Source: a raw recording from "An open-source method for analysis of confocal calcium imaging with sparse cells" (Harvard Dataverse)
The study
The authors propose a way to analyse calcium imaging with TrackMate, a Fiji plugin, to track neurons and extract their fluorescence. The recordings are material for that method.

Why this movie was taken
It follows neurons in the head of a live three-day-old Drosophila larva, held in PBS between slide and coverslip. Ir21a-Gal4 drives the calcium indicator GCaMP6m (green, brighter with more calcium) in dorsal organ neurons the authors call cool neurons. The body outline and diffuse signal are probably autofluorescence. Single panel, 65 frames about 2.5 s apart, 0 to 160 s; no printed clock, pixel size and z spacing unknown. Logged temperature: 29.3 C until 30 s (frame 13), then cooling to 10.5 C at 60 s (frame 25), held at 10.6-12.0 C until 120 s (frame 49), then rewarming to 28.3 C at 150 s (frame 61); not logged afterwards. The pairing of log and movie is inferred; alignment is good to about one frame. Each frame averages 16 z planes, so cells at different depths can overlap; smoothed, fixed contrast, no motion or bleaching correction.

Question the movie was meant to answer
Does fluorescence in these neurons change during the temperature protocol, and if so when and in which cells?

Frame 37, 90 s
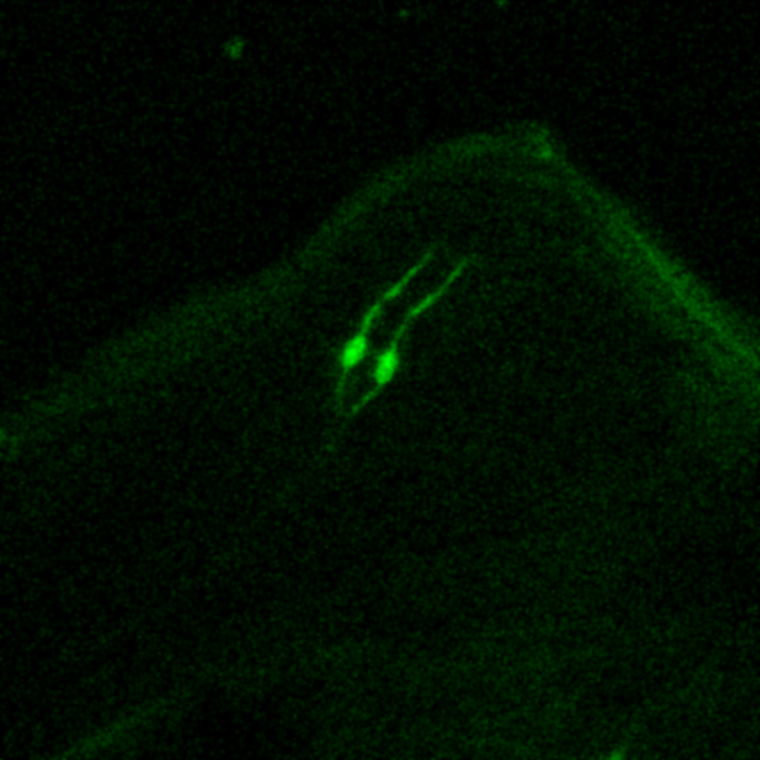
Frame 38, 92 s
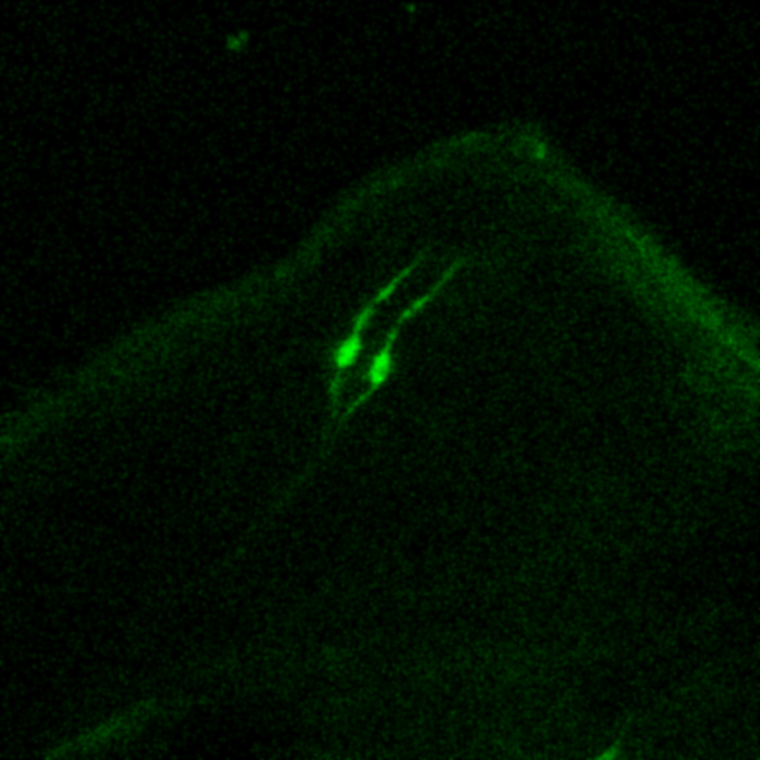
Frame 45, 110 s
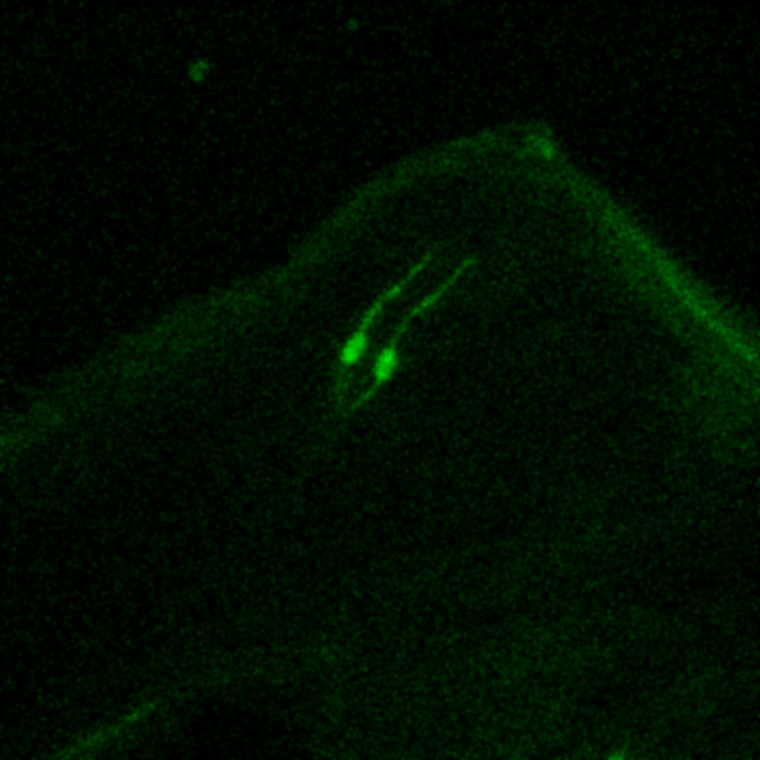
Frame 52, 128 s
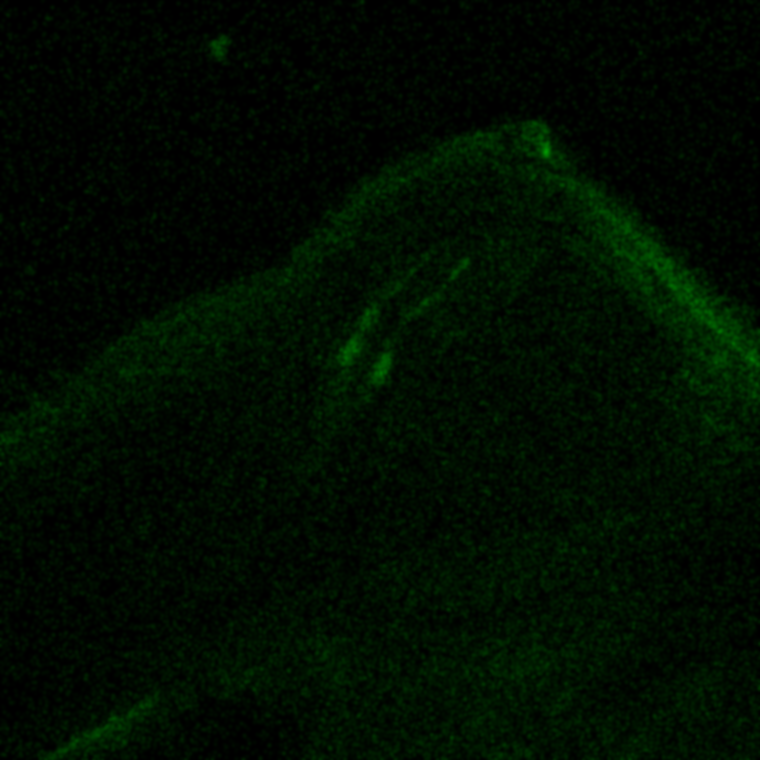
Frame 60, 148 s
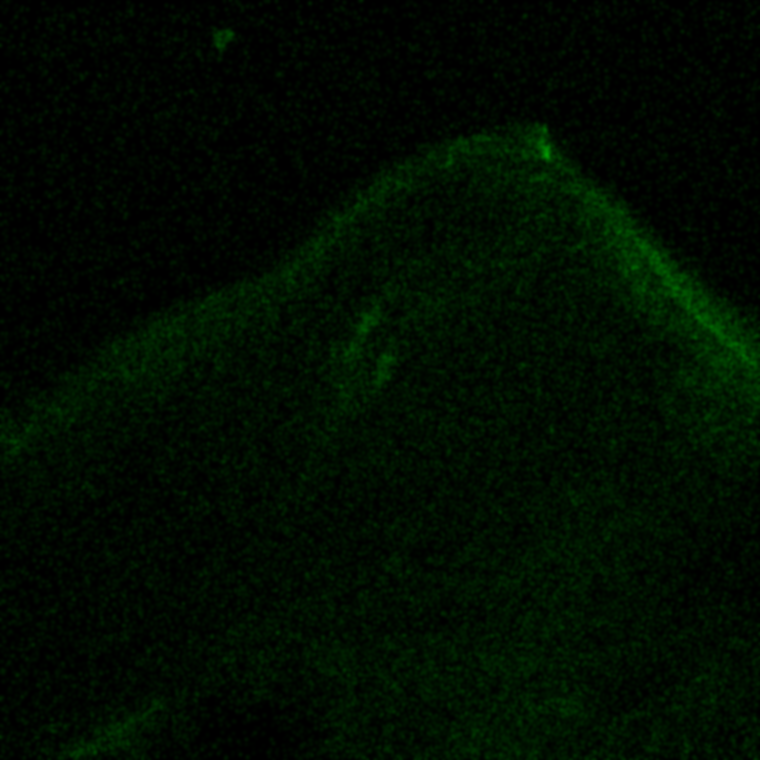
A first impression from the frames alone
On rewarming the sensory dendrite keeps its signal after the axon has lost it. Seen: at 118 s the axon, soma and whole dendrite of this cell are visible. At 122 s the axon is almost gone while the soma and the dendrite ahead of its swelling stay clear. At 128 s the forward dendrite is still a distinct line, nearly as bright as the shrunken soma, while the dendrite base is faint and the axon is not visible. A faint trace persists at 132 s. Established: thin processes with a high surface-to-volume ratio usually clear calcium faster than somata, so a passive decay should remove this segment early. Inference: receptor channels at the sensory end may still admit calcium after the cell has stopped spiking, so the axon reports spiking and the dendrite reports receptor current. Slow clearance in the dendrite is an alternative. The neighbour's forward dendrite fades sooner, so a tilt that favours this one dendrite is the main rival. The notes recorded only that the dendrites fade by about 138 s.

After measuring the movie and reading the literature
Sensory dendrite outlasts the axon on rewarming
In cool-sensing neurons of three fly larvae, the calcium glow in the axon disappears within seconds of rewarming while the sensory end of the same cell still glows (clear in 4 of 6 cells), and on cooling that sensory end is also slower than the cell body to brighten (6 of 6 cells).

Three needed tests cannot be run: a calcium-insensitive reference, the raw z planes, and block of spiking or voltage-gated calcium entry. The cause is therefore open, and averaging 16 planes could contribute if axons left the stack on warming.

What is seen: the reported cell loses its axon signal first and its sensory dendrite last. In frames 51-53, about 5-10 s after warming starts, the axon is at zero (-0.03+-0.03), the soma holds 25% and the forward dendrite 48%. Half-loss falls at frames 48.8, 50.3 and 52.1.

Across three recordings the dendrite exceeds the axon tightly in 4 of 6 cells; the other two axons are too dim to judge well. It exceeds the soma in 4 of 6 cells and not in the other two. By half-loss time it trails the soma clearly in only 3 of 6, and is earlier in main L and slightly so in temphold_3 L. The neighbour in this movie is thus a real exception, as the first reader noticed.

Cooling adds information the reader did not use. The dendrite rises after the soma in 6 of 6 cells and 7-10 s after the axon in the 4 with measurable axons. At equal soma brightness it is dimmer going up than going down in 6 of 6, though soma adaptation or bleaching during the hold may add to that loop. A detection limit gives late on and early off; saturation gives early on and late off. Late on and late off, relative to the axon in 4 of 4 measurable cells, needs different kinetics or a focus artefact.

On focus, dendrite width does not broaden, main shifts by 1-5 px and body brightness changes by a few percent. Against this, temphold_1 moves at the critical frames and 5 of 6 axons are dimmer in frames 51-53 than in the warm baseline, which undershoot, bleaching or depth could cause.

The proposed mechanism is not established. Simple receptor-current reporting predicts that the receptor end rises first; it lags. Slow filling and emptying of the dendrite fits both ends; slow build-up of receptor calcium in the receptor-rich bulb remains possible. That axon calcium follows spiking was not measured.

Nearest work, PMC8055001, measured whole neurons: persistence in cold, rapid drop on warming. In the worm neuron AFD, ending and soma are nearly simultaneous. A within-cell axon-to-dendrite order in these cool cells is what remains new, in six cells from three recordings; the source article itself was not readable.

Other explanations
(1) Receptor current continues after spiking stops (first reader): about 0.25. For: IR25a/IR21a/IR93a proteins are enriched in the dendritic bulbs. Against its simple form: the receptor end should rise first on cooling, but it lags the soma in 6 of 6. It survives if receptor calcium builds up slowly. Untested.
(2) Tilt, focus or thermal drift, with 16-plane averaging: about 0.15. For: temphold_1 moves at frames 49-51 and a faint anterior spot appears at frame 50. In addition, 5 of 6 axons are brighter in the warm baseline than in frames 51-53 (e.g. 13.2 vs 1.2), which could be true undershoot, bleaching or axon leaving the stack. Against: main shifts only 1-5 px at frames 47-52; dendrite width is stable, 7/7, 7/6, 11/9, 6/6, 8/8, 8/9 px hold vs 51-53, though this does not test the axon's depth; body intensity changes only a few percent; the pattern recurs in three recordings.
(3) Detection limit (dim axon lost first): about 0.05; normalised axons are at zero and lead at onset in 4 of 4 measurable. In main L and temphold_3 L, late on but not late off than soma, a threshold-like readout is not excluded.
(4) Sensor saturation in the dendrite: about 0.03; it predicts an early rise, but the rise is late.
(5) Calcium spreading passively outward from the soma: about 0.15 as contributor. For: base, mid, tip order on cooling. Against: in main R the base holds 0.09 while the forward part holds 0.48.

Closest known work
Nearest: PMC8055001 (opened, passages): same genotype, similar cool hold; DOCC signal falls only subtly in the hold and rapidly to pre-stimulus level on warming, measured per neuron. Left as new: the split between axon, soma and forward dendrite within a cell, and its order. PMC7253067 (opened, passages): in the C. elegans thermosensor AFD, sensory ending and soma calcium are nearly simultaneous - same comparison, different result. PMC6664352 (opened, passages): mammalian review; decay expected slower in soma than proximal dendrite, and axonal calcium enters through voltage-gated channels. PMC4851551 (opened, passages): IR25a in dendritic bulbs, cooling responses. PMC11459462 (opened, passages): A-type and B-type DOCCs differ between cells, not between parts. PMC9701816 and PMC10641456 (opened, passages): no compartment timing in the passages returned. Klein 2015, Hernandez-Nunez 2021, Budelli 2019 and Clark 2006 were not read.

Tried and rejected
Detection limit (self-normalised traces and null paths) and fixed nonlinearity or saturation (matched soma brightness), rejected for the cells measured at both ends only. Jitter loss: refined and wide windows agree for main R, temphold_3 R and temphold_1; the wide window fails for the main L and temphold_3 L axons, whose timings I withdraw. My earlier claim that the axon led in all six cells is narrowed to 4 of 4 measurable. Line-width test for dendrite defocus found no broadening, but cannot test axon depth. First registration of temphold_1 hit its limit and was redone. Main frames 1-10 register poorly, so baselines use frames 9-12 and are approximate; frames 9-10 of main are at the search limit. Swelling in main left cell probably a third cell, not used.

